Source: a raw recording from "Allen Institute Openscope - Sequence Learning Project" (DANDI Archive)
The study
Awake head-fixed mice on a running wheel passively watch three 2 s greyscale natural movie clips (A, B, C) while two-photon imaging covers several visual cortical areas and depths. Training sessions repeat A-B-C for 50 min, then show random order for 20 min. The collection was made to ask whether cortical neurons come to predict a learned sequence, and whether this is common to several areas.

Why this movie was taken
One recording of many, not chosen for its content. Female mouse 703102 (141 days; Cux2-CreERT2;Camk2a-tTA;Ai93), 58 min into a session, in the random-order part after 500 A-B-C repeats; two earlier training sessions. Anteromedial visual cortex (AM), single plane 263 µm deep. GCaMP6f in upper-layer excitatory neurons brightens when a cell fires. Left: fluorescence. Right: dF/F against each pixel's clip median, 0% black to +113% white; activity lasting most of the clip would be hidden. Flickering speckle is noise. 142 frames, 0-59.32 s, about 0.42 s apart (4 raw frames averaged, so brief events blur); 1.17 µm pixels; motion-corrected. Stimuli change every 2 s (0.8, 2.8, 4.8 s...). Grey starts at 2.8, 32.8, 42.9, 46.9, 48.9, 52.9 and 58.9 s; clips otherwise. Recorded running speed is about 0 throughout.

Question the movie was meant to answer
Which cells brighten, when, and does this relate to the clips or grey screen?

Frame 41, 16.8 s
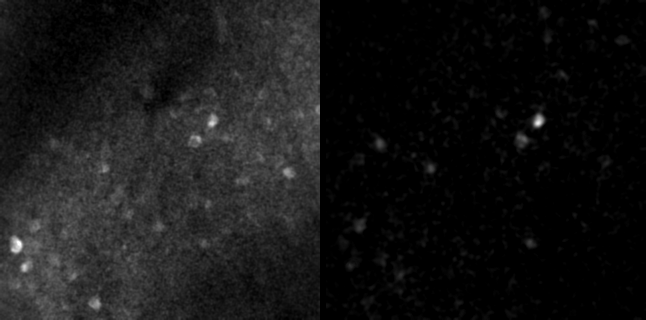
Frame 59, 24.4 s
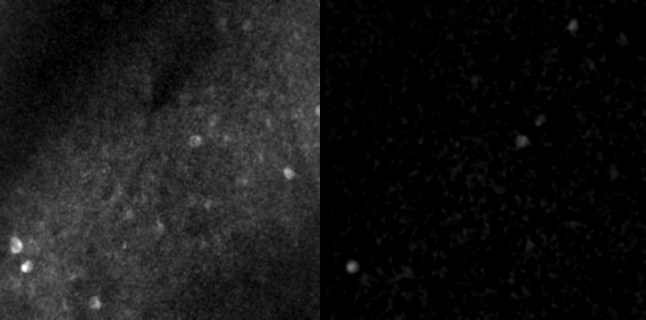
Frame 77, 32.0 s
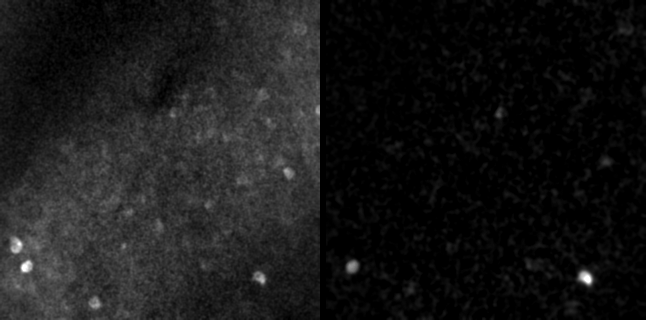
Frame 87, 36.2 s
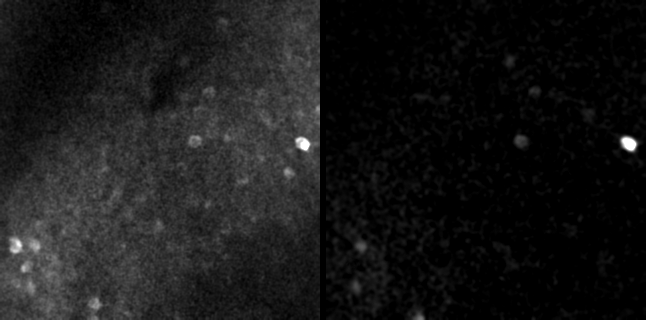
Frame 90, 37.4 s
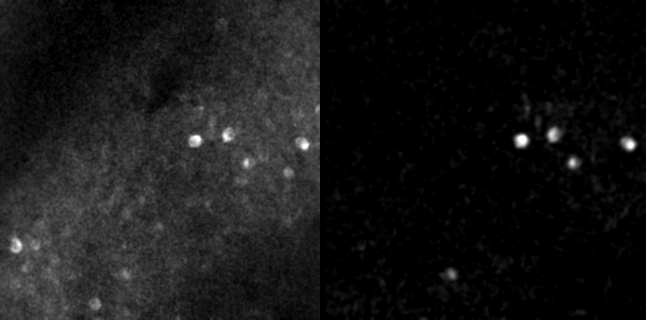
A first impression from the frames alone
A neuron marks most ends of clip C, starting before the switch and regardless of what follows. Seen: it is raised around the ends of C at 16.8, 22.8, 24.8, 28.8, 36.8 and 46.9 s, often before the change, and hardly at other times; it is quiet as the last C ends near 58.9 s. A, B, C or grey followed. Known: C was followed by A in training. Inference: it could prefer late images in C, signal offset, or carry a learned expectation of A that does not depend on what arrives. Starting before the switch argues against pure offset drive; the bout at 36.6-37.9 s outlasting the switch argues against late images alone.

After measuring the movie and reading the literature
End-of-clip neuron already fired before sequence training
One neuron in a mouse's visual cortex lit up around the end of one film clip on 6 of 8 showings, and what appears to be the same neuron did so on 5 or 6 of 10 showings in the first minute of sequence training, so a learned expectation is not needed to explain it.

What cannot be tested comes first: without the clip images, the raw frame rate, eye position or a session with late C removed, the cause of this response is inferred.

The response itself is real. The left and lower cell of the central pair brightens at six of eight C ends and at none of 22 other ends. Label shuffling gives p=0.004 after correction for picking it from 70 cells. It fails at 0.8 s, which the first reader did not list, and at 58.9 s, where 0.4 s of movie remains. Motion and repeated frames do not explain it. B, C, A or grey followed the responses, but A only once.

The reading as learned expectation is not supported. The first reader said that the same response before any A-B-C training would rule it out. Recording 16015704 is this mouse a week earlier, in the first minute of its first training session, and its image registers to this field at 0.65, against 0.18 or less elsewhere. A soma within about 2 px of the target responds at five of ten C ends in a strict window and six in a wider one, including the first. Only two of 78 cells there pass as C-end cells, and one is this one. Against this, two of ten C ends gave nothing, and one bout came in mid-B. A always followed C that day; in the random-order movie, A not preceded by C evokes nothing. That both are one neuron is likely, not proven.

I therefore favour a response to the end of C that existed as training began, most simply to its late images. Drive by offset remains open. Half-rise averages 0.15 s before the switch, but each frame averages 0.42 s, which alone can move a response after the switch to before it in an interpolated trace; only one of six trials clearly starts early. Onset is 0.1 s earlier after training, but p=0.27 and running differs.

Cells of this kind are few: one of 70 in this field. At another depth of the same mouse, one cell marks ten of ten B ends and another five of six A ends; two other random-order AM movies and a V1 movie gave no comparable clear case.

Neurons of AM-PM are known to fire in fixed movie segments (PMC10619982), and V1 episodes keep their time over weeks (PMC8397750). In V1, sequence training does raise activity near transitions, but ramping before the next sequence was present at baseline (PMC10849505). No source paper was found. What is left is one example, and a caution: end-of-clip firing after training needs a pre-training control.

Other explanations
OFFSET or transition-out-of-C drive (about 22%): for, five of six rises could fall within a bin of the switch, and peaks come 0-0.45 s after it; against, the 36.8 s trial starts before, and half-rise precedes that of the A-onset cell (that cell may itself be slow). Could also be a component.
LEARNED EXPECTATION OF A (about 4%): for, starts near the end of C whatever follows; against, present in the first minute of training. Half-rise is 0.1 s earlier after training (-0.15 v -0.05 s) but p=0.27 with n=6 v 8, and the mouse ran at 20-32 cm/s on day 134 and was still on day 141. If the two-day match is wrong this rival gains weight.
STATE or gaze (about 3%): running about 0; pupil and eye not recorded in the movie. May explain misses: the upper neighbour is also weak or absent at 0.8, 24.8, 28.8 and 58.9 s (inference).
CHANCE or artefact (about 1%): p=0.004 corrected for 70 cells, motion the same at hits and misses.

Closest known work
PMC10619982 (opened, passages), Purandare and Mehta 2023, nearest: 97% of thalamo-cortical neurons including AM-PM fire in specific movie segments, in immobile mice, and selectivity in visual areas survives scrambling. Same: segment-locked firing in AM of passive mice. Differs: unit recordings, no clip-sequence training. Left as new: only one example at a clip end, seen with random successors and at the start of training.
PMC8397750 (opened, passages), Xia 2021: V1 L2/3 movie responses are sparse episodes fixed in time over weeks with unstable gain. Same: an episode kept across 7 days with variable gain. Differs: V1, GCaMP6s, no random clip order.
PMC10849505 (opened, passages): V1 L2/3 sequence learning. Partly against my reading: after training more cells peak at onsets or just before transitions. For it: ramping before the next sequence was present at baseline and did not change. Differs: gratings, V1.
PMC4617602 (abstract only): human MTL neurons fire earlier in anticipation after learning; the effect proposed, not seen here.

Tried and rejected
Calibrating frame stamps from grey-to-clip switches: too noisy. Day-134 circular-shift test p=0.12: confounded by the 6 s period, replaced by random placement, p=0.002. Matching the 175 um movie to this field: no match, so its cells are other neurons. Screen counts in the dim movies (over 250 peaks) are mostly noise and not used as cell counts; the screen does recover the target and A cells in the main movie. My earlier wording that end-of-clip tuning is common here is withdrawn: 1 of 70 cells in this field.

